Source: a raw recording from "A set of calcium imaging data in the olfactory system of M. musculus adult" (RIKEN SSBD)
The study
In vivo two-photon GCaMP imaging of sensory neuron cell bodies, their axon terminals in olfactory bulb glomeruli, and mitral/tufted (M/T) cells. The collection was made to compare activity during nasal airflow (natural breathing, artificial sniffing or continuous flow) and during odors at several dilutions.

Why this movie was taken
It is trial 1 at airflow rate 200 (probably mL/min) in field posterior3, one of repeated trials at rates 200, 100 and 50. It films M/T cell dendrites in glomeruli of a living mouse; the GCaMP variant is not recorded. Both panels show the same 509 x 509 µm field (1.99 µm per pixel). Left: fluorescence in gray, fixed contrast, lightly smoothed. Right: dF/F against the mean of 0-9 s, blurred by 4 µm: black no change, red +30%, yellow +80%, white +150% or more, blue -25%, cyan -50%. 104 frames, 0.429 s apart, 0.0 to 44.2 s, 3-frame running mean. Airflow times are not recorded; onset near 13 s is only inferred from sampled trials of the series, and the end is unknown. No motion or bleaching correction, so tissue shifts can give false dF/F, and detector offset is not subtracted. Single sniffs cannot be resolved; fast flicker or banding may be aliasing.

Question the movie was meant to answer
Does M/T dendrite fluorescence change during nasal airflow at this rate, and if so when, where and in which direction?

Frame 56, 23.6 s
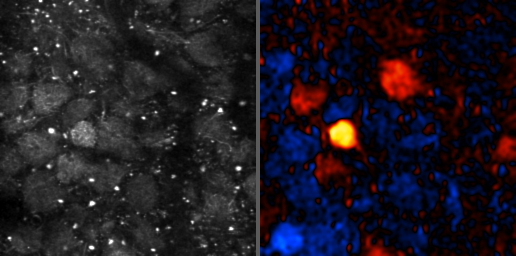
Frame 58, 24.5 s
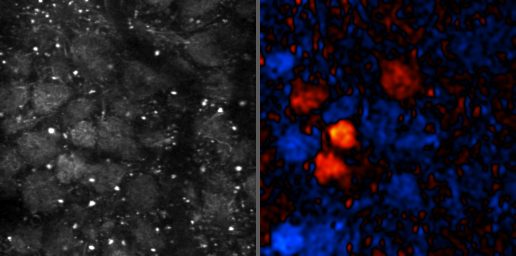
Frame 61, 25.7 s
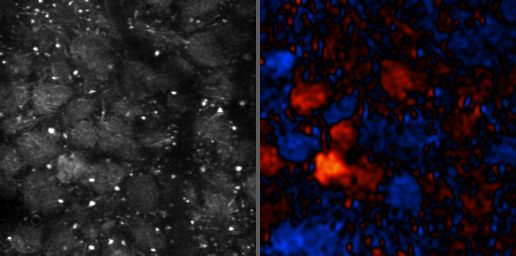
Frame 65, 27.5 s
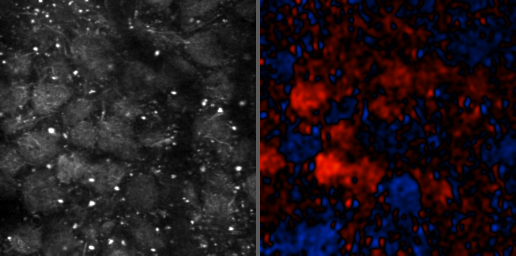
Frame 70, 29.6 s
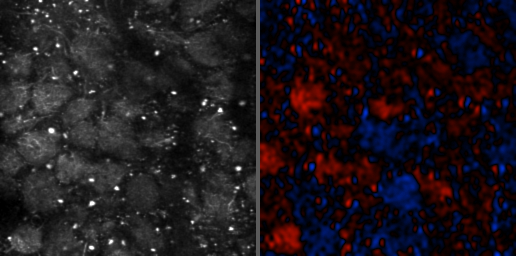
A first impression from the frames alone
One glomerulus becomes suppressed around airflow offset, just as suppression lifts elsewhere. Seen: it is strongly raised at 14.2-15.4 s and has lost this by about 17.6 s. A distinct low filling it is clear from about 23.6-24.5 s, is prominent at 25.7-27.5 s and is still visible near 36 s. In the same period the corner glomerulus and an edge glomerulus recover. Its clean border and opposite course argue against global bleaching. Inference: it may be an off-inhibited glomerulus, perhaps silenced by interneurons recruited by the nearby offset-responding tufts, or it may lose sensory input when airflow ends. The notes mention its slow recovery, not that the low develops around the end of the response.

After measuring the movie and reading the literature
One glomerulus dips when strong airflow ends
In one mouse's smell centre, a single glomerulus (a cluster of nerve endings) lit up when air began flowing through the nose and then, in four of four strong-flow trials, sank below its resting level at about the time the flow probably stopped; the cause is untested.

Untested first: there is no airflow trace, no imaging of this glomerulus's sensory axons, and only one trial each at rates 100 and 50. The cause of the low is therefore open, and the claim covers one glomerulus in one field.

What is seen is solid. In 4 of 4 trials at rate 200 a round glomerulus brightens at onset (+64 to +76%), settles slightly below rest by 18.5-22.5 s (-3 to -8%), then steps to -13 to -17% at 24.5-28 s. The steps (-0.05 to -0.12) exceed any same-spaced step in the quiet parts of the same trial, with a rough null of 12 overlapping windows. The low stops at the glomerular border, survives changes of disk size, division into halves and background subtraction, and comes with no tissue jump. Display smoothing and the running mean could blur its timing, not create it. It lasts until about 33-37 s in three trials and has not fully recovered in 200_4. The first reader missed the shallow earlier low, which in 200_3 is most of the effect.

It is less exceptional than the title suggests. A glomerulus to its left shows a smaller step in 4 of 4 trials and another in 3 of 4, and the thresholds that made the target unique were chosen afterwards.

Offset near 23 s is inferred, because sustained glomeruli fall, an off-responder rises and the corner glomerulus starts to recover within about two seconds.

In the single trials at 100 and 50 the glomerulus is lower during flow (-11%) and rises afterwards. Part of this difference is field-wide, and the rise at 100 reverses to a slight fall when the surround is fully subtracted; the rise at 50 holds. Rate dependence is thus suggestive only.

Inhibition from the off-responder is unlikely as sole cause, since that glomerulus peaks equally at every rate while the target's low does not. Mere loss of input cannot take the signal below rest. I favour a slow suppression after the burst, partly masked by weak drive during strong flow and exposed when the drive ends (45%); silenced receptor neurons are the main rival.

The record has no paper and the probable one, Iwata et al. 2017, could not be read. The nearest opened paper, PMC8474650, reports rare M/T glomeruli with off responses or off activity followed by suppression for odours. What remains is one airflow-driven case, a new case of a known kind.

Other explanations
1) Inhibition recruited by the nearby off-responding glomerulus, as the first reader proposed. For: same moment, about 75 px away. Against: its peak is the same at all rates (0.60-0.75 in four 200 trials, 0.70 at 100, 0.72 at 50) while the target's post level goes from -0.16 to +0.03, and neither leads consistently (0.43 s frames and 3-frame averaging cannot settle order). As sole cause 10%; a contribution is not excluded.
2) Peripheral: receptor neurons adapted or silenced after strong flow. For: fits a low lasting 9-14 s or more that is deepest at 200. Against: nothing measured here; needs axon imaging. 27%. Simple loss of flow input alone does not explain a level below the pre-flow rest.
3) Slow undershoot after the onset burst, with no offset event. For: an undershoot follows the burst at every rate, and 200_3 is mostly this. Against: step exceeds the within-trial null in 4 of 4, though barely in 200_2's and 200_3's own noise terms (-0.111 vs -0.048; -0.050 vs -0.019); burst size is the same at all rates. 10%.
4) Change in field-wide neuropil or breathing at offset. For: whole-field level also differs by rate. Against: step persists or grows on ring subtraction at 200. 5%.
5) Drift, focus, bleaching or display artefact: 3%.

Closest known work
Nearest: PMC8474650 (opened, passages). Same: M/T output glomeruli with rare complex dynamics, 28/500 on and off, 2/500 off, 2/500 off increase then suppression, 9/500 suppressed. Different: odour, not clean airflow; no on-burst glomerulus with a low after offset in the passages read. What is left as new is only this one airflow case.
PMC11908152 (opened, passages): M/T glomeruli suppressed at low and excited at high odour concentration; same strength-dependent balance, but measured during odour.
PMC3578271 (opened, passages): juxtaglomerular OFF and INHIBITED cells; inhibited cells recover quickly at offset, the opposite course.
PMC6397952 (opened, passages): M/T cells sensitive to odour increments or decrements.
PMC3027679 (opened, passages): nasal flow rate reshapes rat bulb activity; continuous flow gives continuous firing; no offset low in passages read.
PMC13116878 (opened, passages): basal glomerular activity falls with nostril plugging.
PMC3610170, PMC4219419, PMC8275716 (opened): no such case in passages searched.

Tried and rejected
Drift, focus and bleaching. Could processing make it? The source is one raw optical plane, with display smoothing, gamma and a 3-frame running mean: the mean can blur timing by about 0.4 s but cannot create a low lasting 9 s or more; F0 choice sets the zero level but not the plateau-to-post step, and light smoothing cannot explain a low that holds in the disk's centre and all halves. Off-responder as sole cause: amplitude does not vary with rate. Onset burst size as predictor: same at all rates. Order of events at offset: inconclusive. Uniqueness in the field: weakened by smaller steps in two other glomeruli. Not testable: axon input, extra 50 or 100 trials, true flow times.

